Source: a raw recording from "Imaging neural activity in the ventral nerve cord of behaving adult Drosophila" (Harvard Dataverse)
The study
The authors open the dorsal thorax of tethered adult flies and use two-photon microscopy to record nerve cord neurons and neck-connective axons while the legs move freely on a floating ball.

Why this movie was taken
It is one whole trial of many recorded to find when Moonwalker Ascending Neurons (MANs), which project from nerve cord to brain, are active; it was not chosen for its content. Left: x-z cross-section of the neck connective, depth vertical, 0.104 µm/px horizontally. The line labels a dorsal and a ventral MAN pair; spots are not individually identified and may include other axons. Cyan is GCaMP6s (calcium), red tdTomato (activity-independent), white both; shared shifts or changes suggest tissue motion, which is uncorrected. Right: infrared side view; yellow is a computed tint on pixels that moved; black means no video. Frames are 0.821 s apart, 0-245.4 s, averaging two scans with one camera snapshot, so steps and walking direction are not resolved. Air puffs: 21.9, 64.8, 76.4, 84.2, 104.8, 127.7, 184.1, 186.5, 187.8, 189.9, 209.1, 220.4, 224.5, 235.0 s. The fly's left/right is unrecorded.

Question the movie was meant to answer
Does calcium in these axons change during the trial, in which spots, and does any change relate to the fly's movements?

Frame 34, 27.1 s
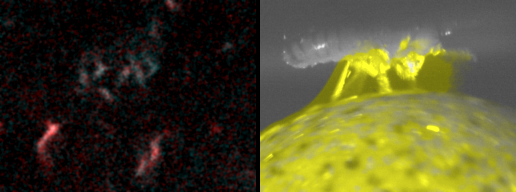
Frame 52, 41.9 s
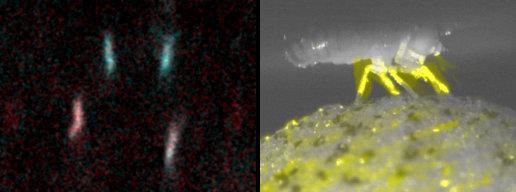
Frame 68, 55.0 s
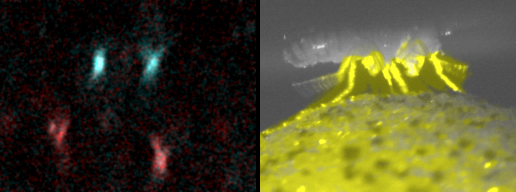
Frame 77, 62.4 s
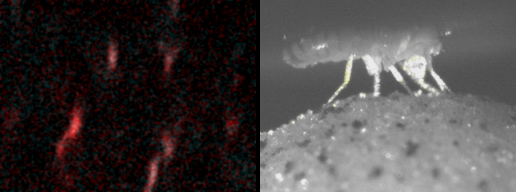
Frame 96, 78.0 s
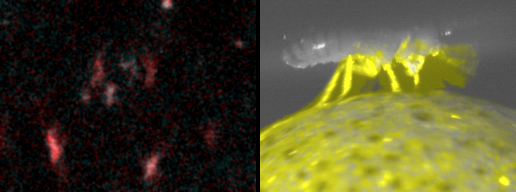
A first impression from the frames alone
Standing posture, not standing itself, may go with dorsal MAN calcium. Seen: at 41.9, 82.1 and 83.7 s the hind legs are drawn under the body with the feet pointing toward the head, and GCaMP6s dominates the dorsal pair. At 14.0, 20.5, 62.4, 69.8, 188.8, 216.7 and 220.0 s a hind leg trails backward and the pair is mainly tdTomato. The stand at 238.0 s, with hind legs under the body, fits too. The stands at 103.4 s (low) and 151.8 s (high) look similar, so the match is imperfect. Inference: leg load or joint-angle feedback, or a braced posture, could sustain the signal without stepping.

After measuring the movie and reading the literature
Nerve signal fades while standing legs stay put
In three flies, calcium in a pair of fibres running from nerve cord to brain fell in 44 of 45 half-still moments when it was high and the hind foot did not move, so an upright or trailing stance does not sustain it; one rarer stance with the feet forward, seen at three stops in one fly, stays untested.

What this cannot show comes first. The stance that made the idea attractive, hind feet slanted toward the head, is held still for only two frame pairs in one fly, and calcium did not fall in either (1.87 to 1.85; 1.83 to 1.83). Force and joint angles were not measured. So the claim is narrowed to upright and trailing stands.

The first reader proposed that standing posture goes with calcium in the dorsal Moonwalker Ascending Neuron pair. The calcium readings are right, although three of the four 'high' frames are moving. Across 21 stops of this trial, hind-leg slant at stop onset tracks calcium (rho 0.82).

It does not hold as a posture signal in upright or trailing stands. When calcium is high and the foot stays within 3 pixels, calcium falls in 44 of 45 frame pairs, over 26 stands in three flies; equally high pairs while moving fall in 48/102, 84/151, 49/77 and 34/48, so picking high values is not the cause. In frames 252-255 the ratio drops from 1.89 to 0.87 with the foot within 2 pixels. The long opening stand has nearly the foot position of frame 178, yet 0.37 against 1.83. Fly4 shows high calcium with trailing hind legs. Adding slant to the previous value lowers held-out R2 from 0.90 to 0.887.

Evidence on the other side: a rank partial of slant given previous calcium is 0.52 (p 0.023), dropping to 0.30 without the three feet-forward stops; decay is slower with forward slant in this trial (rho 0.65, p 0.04; 0.52, p 0.13 with a tracked mask). The lack of a posture correlation in the other flies is weak evidence: fly4 had no feet-forward stop, and the fly1 tracker failed on apparent forward slants.

The best reading is that something done around a stop raises calcium, which then decays. The source paper offers a candidate: dorsal MAN events accompany six-leg pushes on the ball. Three stops here (58, 102, 177) are entered with rising calcium, against 5 of 16 others. That they are pushes is inference; ball direction and height were uninformative. A later screen found MANs encoding pushing and backward walking and no evidence of joint-angle encoding, with a proprioceptor control that was itself weak.

Averaging two scans and one snapshot per 0.82 s could hide a push inside a 'still' frame, and green saturation (5.5% of mask pixels when high) could flatten peaks, but neither makes calcium fall for several frames. What remains open is a feet-forward brace or halt distinct from a push, in one fly.

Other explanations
1. Static posture or joint-angle/load feedback sustains the signal across stances: about 4%. For: rho 0.82 over 21 stops; partial 0.52; slower decay with forward slant (p 0.04 or 0.13). Against: 44/45 falling pairs, trailing legs with high D, no held-out gain.

2. Only a feet-forward brace sustains or drives it: about 10%. For: 3 stops entered rising, and 2 of 2 held pairs flat. Against: one fly, one frame pair each, and ongoing indicator rise or a slow start of decay would look the same. Not excluded.

3. An active halt or backward shove separate from the published push: about 10%. Same three events; cannot be separated from rival 2 or from a push here.

4. Chance or slow behavioural drift produced the rho 0.82: about 15%. The circular-shift test speaks against it, but it is one trial.

5. Imaging artefact: about 2%. A mask that follows the spots gives nearly the same ratio (rho 0.985), and red does not follow the rises.

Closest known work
PMC6197219 (source, opened by passages): nearest. Same neurons and data; dMAN events with six-leg pushes. Differs: event-aligned ball rotation, not posture during stands.

PMC10076225 (opened by passages): ascending-neuron screen including a MAN line, regressing activity on joint angles and behaviours. It found no evidence of joint angles explaining activity, but says its limb-proprioceptor control was also only weakly explained, so joint-angle encoding stays open. MANs encode pushing and backward walking, and forward walking more weakly. Differs: other recordings and indicator; no MAN standing-posture analysis in passages read.

PMC11446846 (opened by passages): 'brake' ascending neurons that halt walking and raise joint resistance. A different cell type; related to rival 3 only.

PMC13009157 (search result only): hair plate detecting anterior leg limits; an untested lead.

Left as new: only that dorsal-pair calcium falls during fixed upright or trailing stands, which is expected of a decaying indicator.

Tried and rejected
Ball direction by template matching: matches only slow frames, no relation to D (rho 0.09, n = 103). Ball-edge height as load proxy: unvalidated and noisy; rho with D in this trial 0.21, with the change in D 0.15, 0.20 and 0.13 in three movies and -0.04 in the fourth; I draw nothing from it. Mean leg x: rho -0.05 in still frames; still-frame foot vs D negative, -0.23 to -0.46 in all four movies, dominated by long stands and, in fly1, tracker errors. Tracker check failed for fly1 forward slants and main frame 155. Legs-forward frames and change in D over all frames: main p 0.10, others 0.23-0.62, same tracker caveat. Script of a check failed; rerun in a check.

Averaging or excerpting: each frame is two scans and one snapshot per 0.82 s, so a brief push inside a 'still' frame can be missed and a snapshot may miss the stance that mattered. Falls lasting several frames are not produced by this. Display ceiling: 5.5% of spot-mask green pixels when D exceeds 1.5, which compresses high values and could flatten peaks, including the two flat pairs. No motion correction: the tracked mask gives rho 0.985 with the fixed region.

